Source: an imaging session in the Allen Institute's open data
# One picture, many sets of cells: timing, recent history and gaze in layer 2/3 of mouse visual cortex

For a full minute a mouse watches the same photograph flash on and off. One neuron in its primary visual cortex answers flash after flash. Then the eye makes a small sideways jump. That neuron falls almost silent, and another, quiet until now, takes over. Eleven seconds later the eye jumps back and they trade places again.

In this patch of cortex no fixed group of cells stood for a picture. One group marked its appearance and a largely different group its disappearance. The first group was weakened by having seen the picture as much as a minute earlier, and the second was not. Gaze helped choose the members of both, and most responding cells quietened while the mouse drank. All measurements below come from one session in one mouse. Results from other work and guesses are marked as such.

## The circuit and the experiment

Excitatory neurons in layer 2/3 of primary visual cortex combine input from layer 4 with input from their neighbours, local inhibition and feedback, and pass the result to higher visual areas. Here 154 of them were imaged 175 µm below the surface, in a field of about 350 by 400 µm, in an adult female mouse. They carried the calcium indicator GCaMP6f. A cell is called active when it produces a detectable calcium transient, which probably favours bursts over single spikes. The surrounding mesh of axons and dendrites, the neuropil, gives a second, pooled measure of local activity. It began to brighten 50–80 ms after each picture appeared and did not do so when a picture was left out, so the stimulus and imaging clocks agree.

For an hour, one of eight natural pictures flashed for 250 ms, followed by 500 ms of grey. The picture repeated until it was swapped for another, and licking at the swap earned water. A few flashes were omitted. The mouse had trained on other pictures and had met these in just one earlier session. Five minutes of grey came before and after the task, and ten showings of a 30-second film closed the session.

For 42 minutes the mouse ran hard, averaging 39 cm/s. It often licked too early, but it reported 97 of 134 changes and only 3 of 21 sham changes. Then it quit, reporting 3 of the last 95. The same cells can therefore be compared in a working and an idle animal.

## Appearance and disappearance recruit different cells

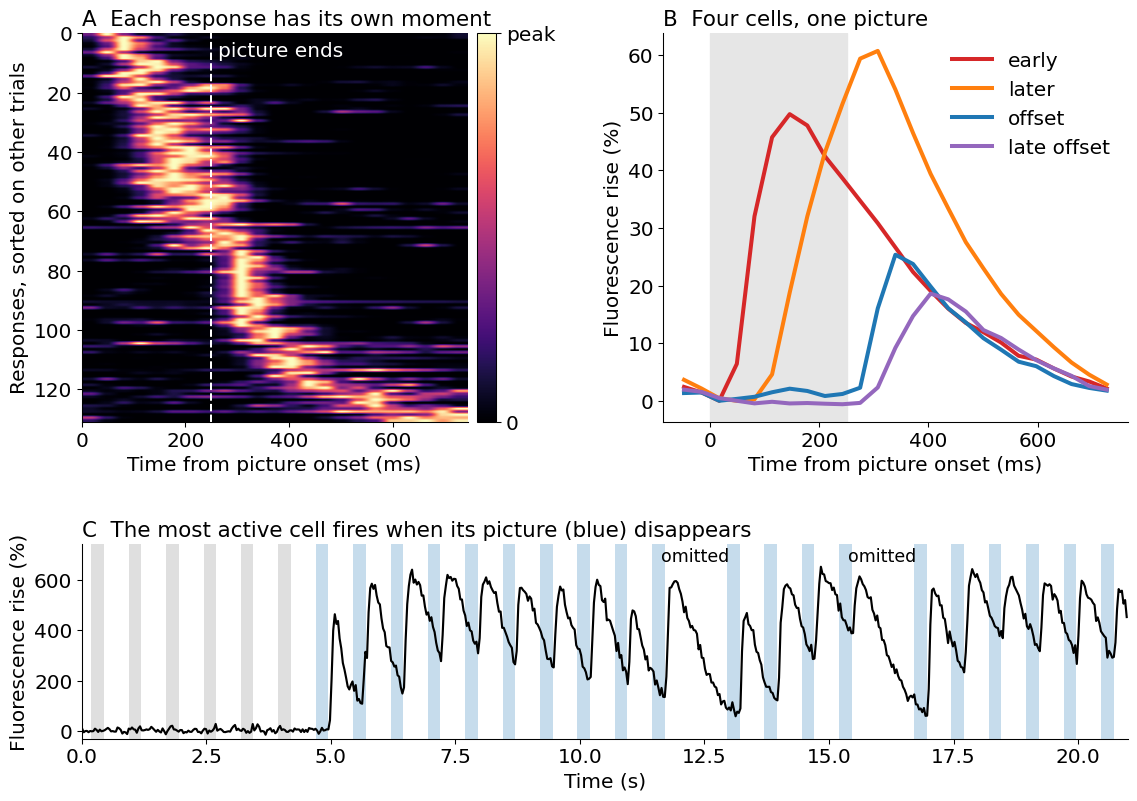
Activity was sparse, with about four cells active on a typical flash. Half the cells, 79, had at least one response, meaning activity that was locked to the flash cycle and occurred on more than 5% of a picture's flashes. Of these, 45 answered only one picture. Even so, the median response occurred on just one flash in ten.

Each of the 131 responses had its own moment (panels A and B), typically reproducible to about 30 ms between separate halves of the trials. Thirty-six peaked early, within 160 ms of onset, and 36 between 160 and 280 ms. The remaining 59, or 45%, peaked after the picture had gone: 45 in an offset wave at 280–450 ms and 14 later in the grey. The wave crested sharply 60 ms after the picture ended, which suggests that the ending triggered it, although picture duration never varied. Forty-four cells responded only to pictures being present, 19 only after they ended, and 16 did both, for different pictures. Stray light from the neuropil is an unlikely source, since 123 responses survived a much stronger correction for it.

The offset wave was not an echo of the onset. The picture-specific patterns in the two periods were each repeatable (correlations of 0.95 and 0.88) but hardly resembled each other (0.10). The set of active cells identified the picture on 73% of held-out flashes while it was on screen and on 49% just afterwards, against 12.5% by chance. A readout built on the onset cells managed only 18% on the offset wave, though the reverse transfer did better, at 37%.

The most active neuron in the field was an offset cell (panel C). It fired when its favourite picture vanished, on 589 of 593 flashes, typically reaching more than six times its resting brightness. It also answered about half the flashes of two other pictures. It alone supplied a third of the summed transient amplitude during the task, a share that its slow calcium decay may inflate. It is left out of the pooled measures of activity and picture identification given here, which it would otherwise distort.

Information about the picture faded quickly, to 19% correct in the last 250 ms of grey and to near chance during an omitted flash. Omissions recruited 1.2 cells, no more than the 1.7 active in an equal stretch of prolonged grey. Only two cells were reliably more active during an omission than during the flash before it.

Stimulus-specific offset responses are known from cat visual cortex (Nikolić and colleagues, 2009). The probable mechanism, untested here, is simple. For a receptive field, the removal of a dark patch is a brightening, so the return to grey acts like a brief negative of the picture and suits different cells. Rebound from inhibition could add to this. Neither requires the circuit to hold the picture in ongoing activity.

## Onset activity remembers for about a minute, and offset activity does not

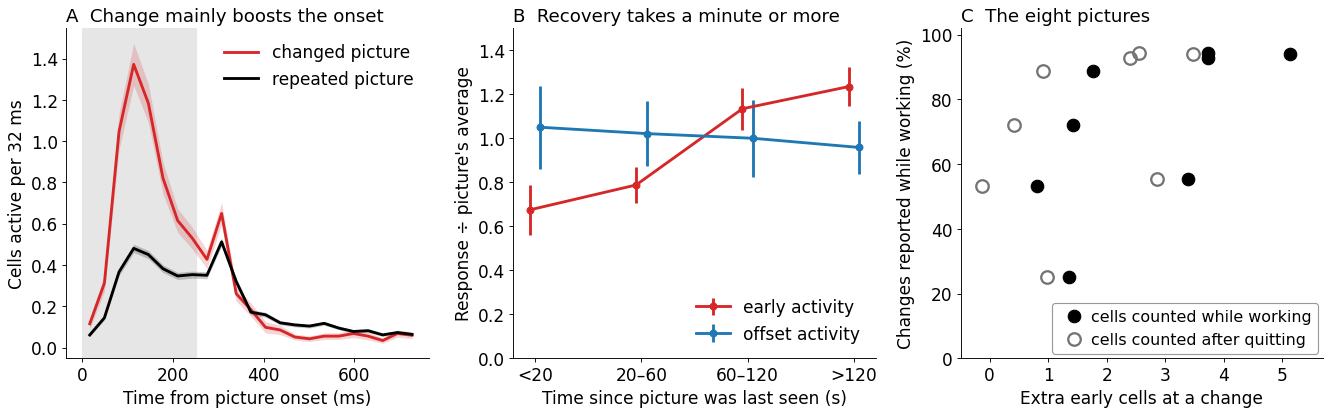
A changed picture recruited 3.5 cells in the first 160 ms, against 1.3 on later repeats, a factor of 2.7 (95% interval 2.5–3.0; panel A). The factor fell to 1.8 in the second half of the flash and to 1.03 (0.90–1.17) in the offset wave. Individual cells agreed: 31 of 36 early responses were larger at a change, but only 17 of 43 offset responses. Braking to lick did not create the contrast. When the mouse sat still throughout, the factors were 3.3 for early and 1.1 for offset activity. When it ran on through a missed change they were closer, at 2.0 and 1.4.

Adaptation set in fast. After a missed change, early activity had reached its repeat level by the second flash. One omitted flash restored a little, enlarging the next early response by 42% and leaving the offset wave unaltered.

Full recovery was surprisingly slow (panel B). A picture returning within 20 seconds of its last showing recruited 67% of the early cells that it averaged at a change. After 20–60 seconds it recruited 79%, after one to two minutes 113%, and after longer absences 123%. Other pictures had been flashing all the while, so the trace was specific to the absent picture. Longer absences also held more intervening pictures, so either time or those pictures could have erased it.

This relation held after allowing for the preceding picture, running, pupil size, gaze, recent reward and time in the session (correlation 0.27 over 227 changes, p = 0.0001). It appeared both before and after the mouse quit. Time until the picture's next showing, which cannot be a cause, predicted nothing. The offset wave showed no such memory (−0.05). The evidence was clearest in the cells' transients, borderline in the neuropil (0.14, p = 0.05) and not significant in the cells' average brightness after strong neuropil correction.

The outgoing picture also left a mark. Changes away from the two pictures that drove the field hardest recruited about a quarter fewer early cells than expected, as if pictures shared some tiring inputs. This is less secure: one weakly driving picture did the same, and the overall effect was not significant when transients were weighted by size.

Hu and colleagues (2021) showed that depressing synapses, modelled with a recovery time of 1.5 seconds, can supply the memory this task needs. That fits the quick drop and the partial recovery after an omission. It cannot by itself produce a trace lasting a minute, so a second, slower process is probably at work. Since the offset wave largely escapes both, a general loss of excitability across the circuit is unlikely. My guess is that the memory lies in the particular inputs that carry each picture's onset. Whether it is especially strong for pictures as new as these cannot be told from one day.

## The early burst loosely tracks which changes get noticed

The pictures were far from equally detectable. While working, the mouse reported between 25% and 94% of changes, depending on the incoming picture. Pictures that recruited more extra early cells at a change were reported more often (panel C above; rank correlation 0.88). With only eight pictures this is a loose estimate: it was 0.76 for the neuropil and 0.57 for transient size. With cells counted after the mouse quit, independently of those reports, it was 0.52 and no longer significant. The steady early response to repeats predicted little (0.29).

Reported changes recruited 4.8 early cells and missed changes 2.4, roughly 300 ms before the typical lick. Part of that gap reflected which picture was shown. For the same picture it shrank to 1.4 cells (p = 0.007), and it was absent from transient size and from the neuropil.

A downstream circuit that triggers licking when onset activity exceeds its adapted level would behave roughly this way. Two observations limit that reading. The burst persisted after the mouse quit, at 2.4 times the repeat level, so it does not compel a lick. And the minute-long recovery had no visible effect on behaviour: the mouse reported 76% of pictures returning within 20 seconds (13 of 17) and 76% of those absent for over two minutes (38 of 50). This patch seems to reflect how conspicuous a change is more than what the animal decides.

## Small eye movements exchange the responding cells

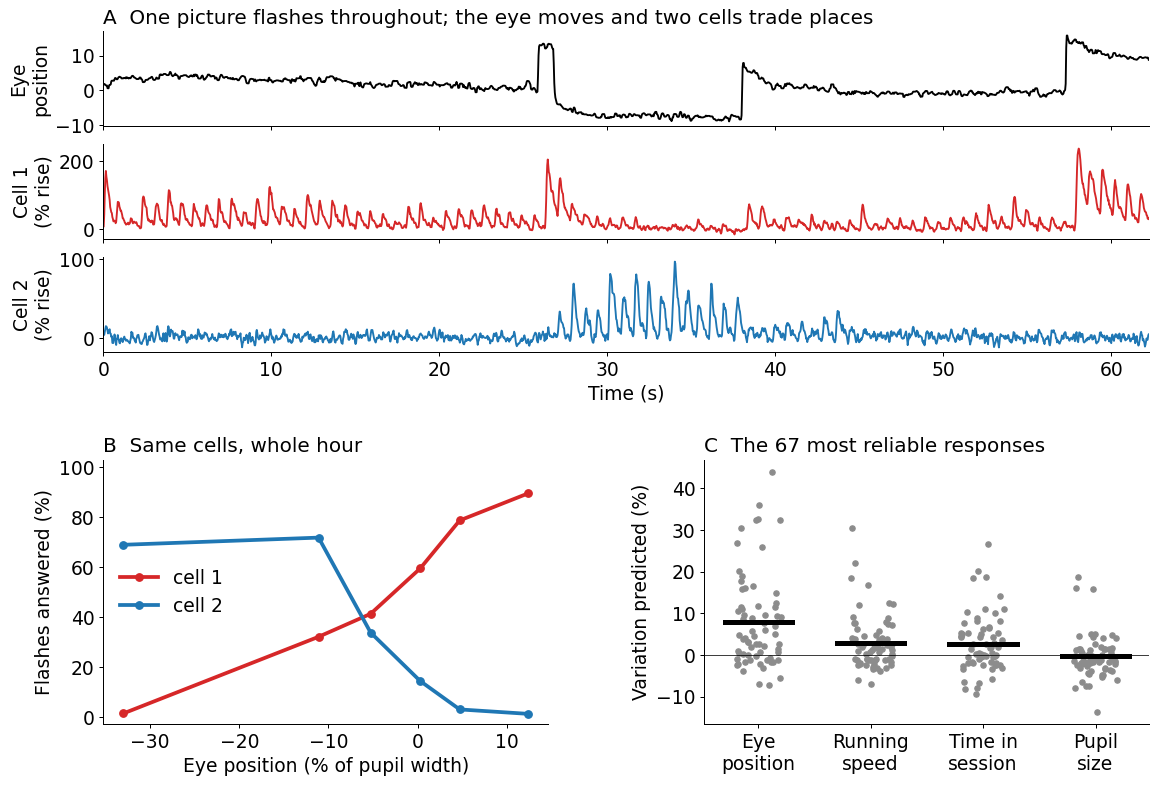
The two cells of the opening paragraph lay about 150 µm apart and preferred the same picture (panel A). Across a sideways shift of the eye by a quarter of the pupil's width, one went from answering 32% of flashes to 90%, while the other went from 72% to 1% (panel B).

They are an unusually strong example of a common effect. Among the 67 responses that occurred on more than a tenth of flashes, horizontal eye position predicted on average 8% of the flash-to-flash variation in held-out trials, and up to 44% (panel C). Running speed and time in the session each predicted 3%, and pupil size nothing. Most variation remained unexplained, but gaze was the best single predictor. For 37 responses, in 29 cells, it added information beyond running, pupil size, time and brain motion together. About equal numbers favoured each direction, so gaze changed which cells were active.

The eye's own jumps provide a test that slow drift cannot pass. When gaze shifted in the middle of a run of identical pictures, the pattern of activity moved in the direction predicted from other runs in 143 of 172 cases. It did so in 63 of 80 cases in which running speed stayed steady.

Gaze also mimicked a changing code. After the mouse quit, its eye often rested further to one side. The response pattern then correlated only 0.36 with the pattern from the working period, but 0.70 on flashes when the eye was back in its former position. Two halves of the working period, with more trials, agreed at 0.94, so gaze probably accounts for only part of the change.

The likely mechanism is that each eye movement slides the picture across small receptive fields, carrying an edge into one and out of another. A cell could then favour opposite gaze directions for different pictures. Yet of nine cells sensitive to gaze for several pictures, only one did, so a signal of eye position itself is not excluded. Running and arousal are known to contribute to apparent drift in visual cortex (Sadeh and Clopath, 2022). In this head-fixed mouse, gaze did more than either to explain the variation of single responses.

## The circuit quietens for a second and a half during drinking

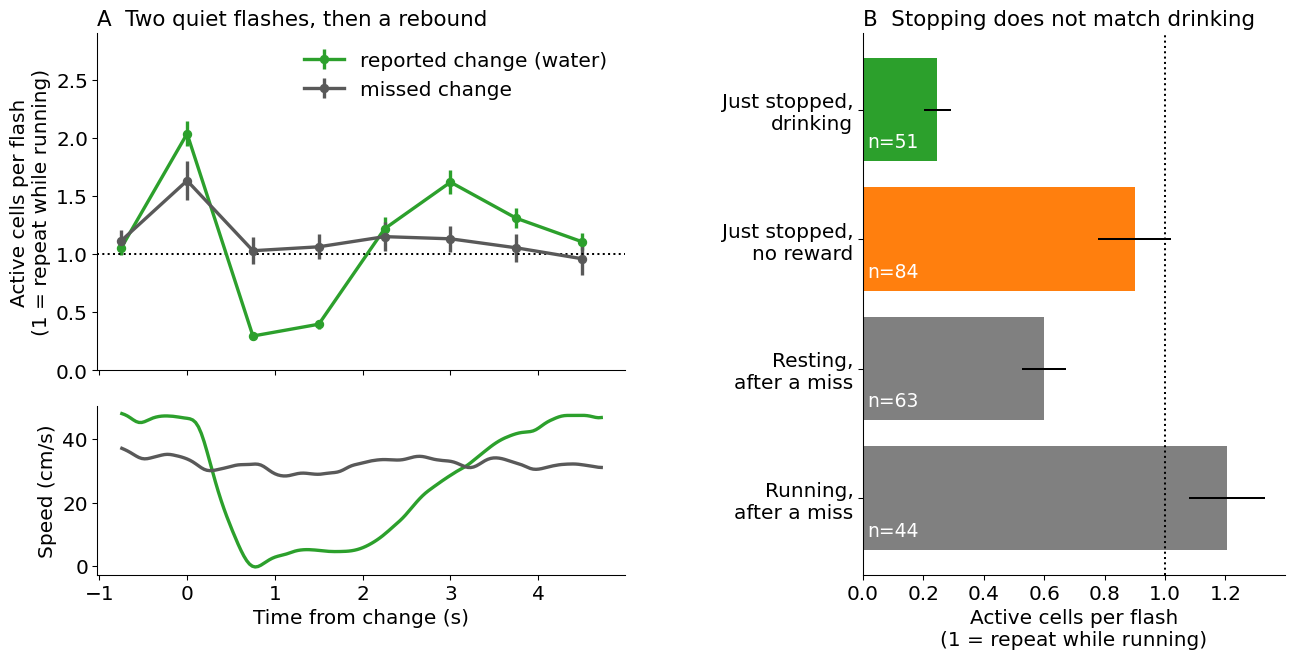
After a reported change the mouse stopped and drank while the pictures kept flashing. The next two flashes recruited only 30% and 40% of the cells that the same picture recruited during running (panel A). Activity fell in 42 of the 47 cells active enough to judge, and the neuropil response fell to 56% and 80% on the two flashes. As the mouse set off again, recruitment overshot to 162%, three seconds after the change. The dominant offset cell was an exception and kept 94% of its response during drinking.

This dip could easily be mistaken for deep adaptation to the new picture. But when the working mouse missed a change and ran on, the next flash recruited 103%. Nor were the cells exhausted by the burst, since larger bursts were followed by slightly larger responses. The eye stayed open, gaze and pupil barely altered, and the brain slid sideways by less than 2 µm on average.

Stopping alone did not reproduce the dip (panel B). With the mouse motionless and drinking, a flash recruited 25%. Within two seconds of an unrewarded halt it still recruited 90% (p < 0.001 for the difference), and an unrewarded lick with a sharp slowdown left 97%. Even in a resting mouse, typically 12 seconds after its last run and nearly always after quitting, the flash after a miss recruited 60%. These contrasts were clear in the cells' transients but not in their average brightness or the neuropil, so the extra effect of drinking is tentative.

Quitting itself did little to the amount of activity. In the idle mouse a flash recruited 4.7 cells during running and 2.8 at rest, compared with 4.1 in the running, working mouse. Running is known to enlarge visual responses, although the role of the different inhibitory cell types is disputed (Pakan and colleagues, 2016). Losing that boost probably contributes to the dip but seems too small an effect to explain it. My guess is an added inhibition tied to reward, sustained licking or swallowing, which came together here.

## A film draws on the cells afresh, and neighbours share little

Cells that ignored the eight pictures were not simply unresponsive. The film drove repeatable activity in 87 cells, including 59% of those without a picture response and 54% of those with one. A cell's activity in the task said nothing about its activity in the film (rank correlation 0.04), although it carried over well from the working to the idle period (0.77). The dominant offset cell dropped to 59th place. Because cells had to be active at some point to be found at all, this independence may be somewhat exaggerated.

The average cell produced 1.1 transients a minute on the grey screen, both before and after the task, 2.5 during the task and 4.5 during the film. The first eight seconds of the film, arriving after five minutes of grey, evoked about twice the activity of the strongest of their nine later showings. Slow adaptation could explain this, but so could arousal, since the pupil widened sharply and the resting mouse broke into a sprint.

Position in the field did not predict picture preference. Similarity of preference was unrelated to the distance between cells (correlation 0.02). Shared flash-to-flash fluctuations were weak, about 0.015 at all distances beyond 50 µm. They reached 0.06 within 25 µm, where touching cells can share light. Cells with different preferences are thus intermingled, as expected in mouse visual cortex. Each probably waits for a narrow conjunction of pattern, retinal position and timing, which would explain why both a new stimulus and a small turn of the eye bring a different minority into play.

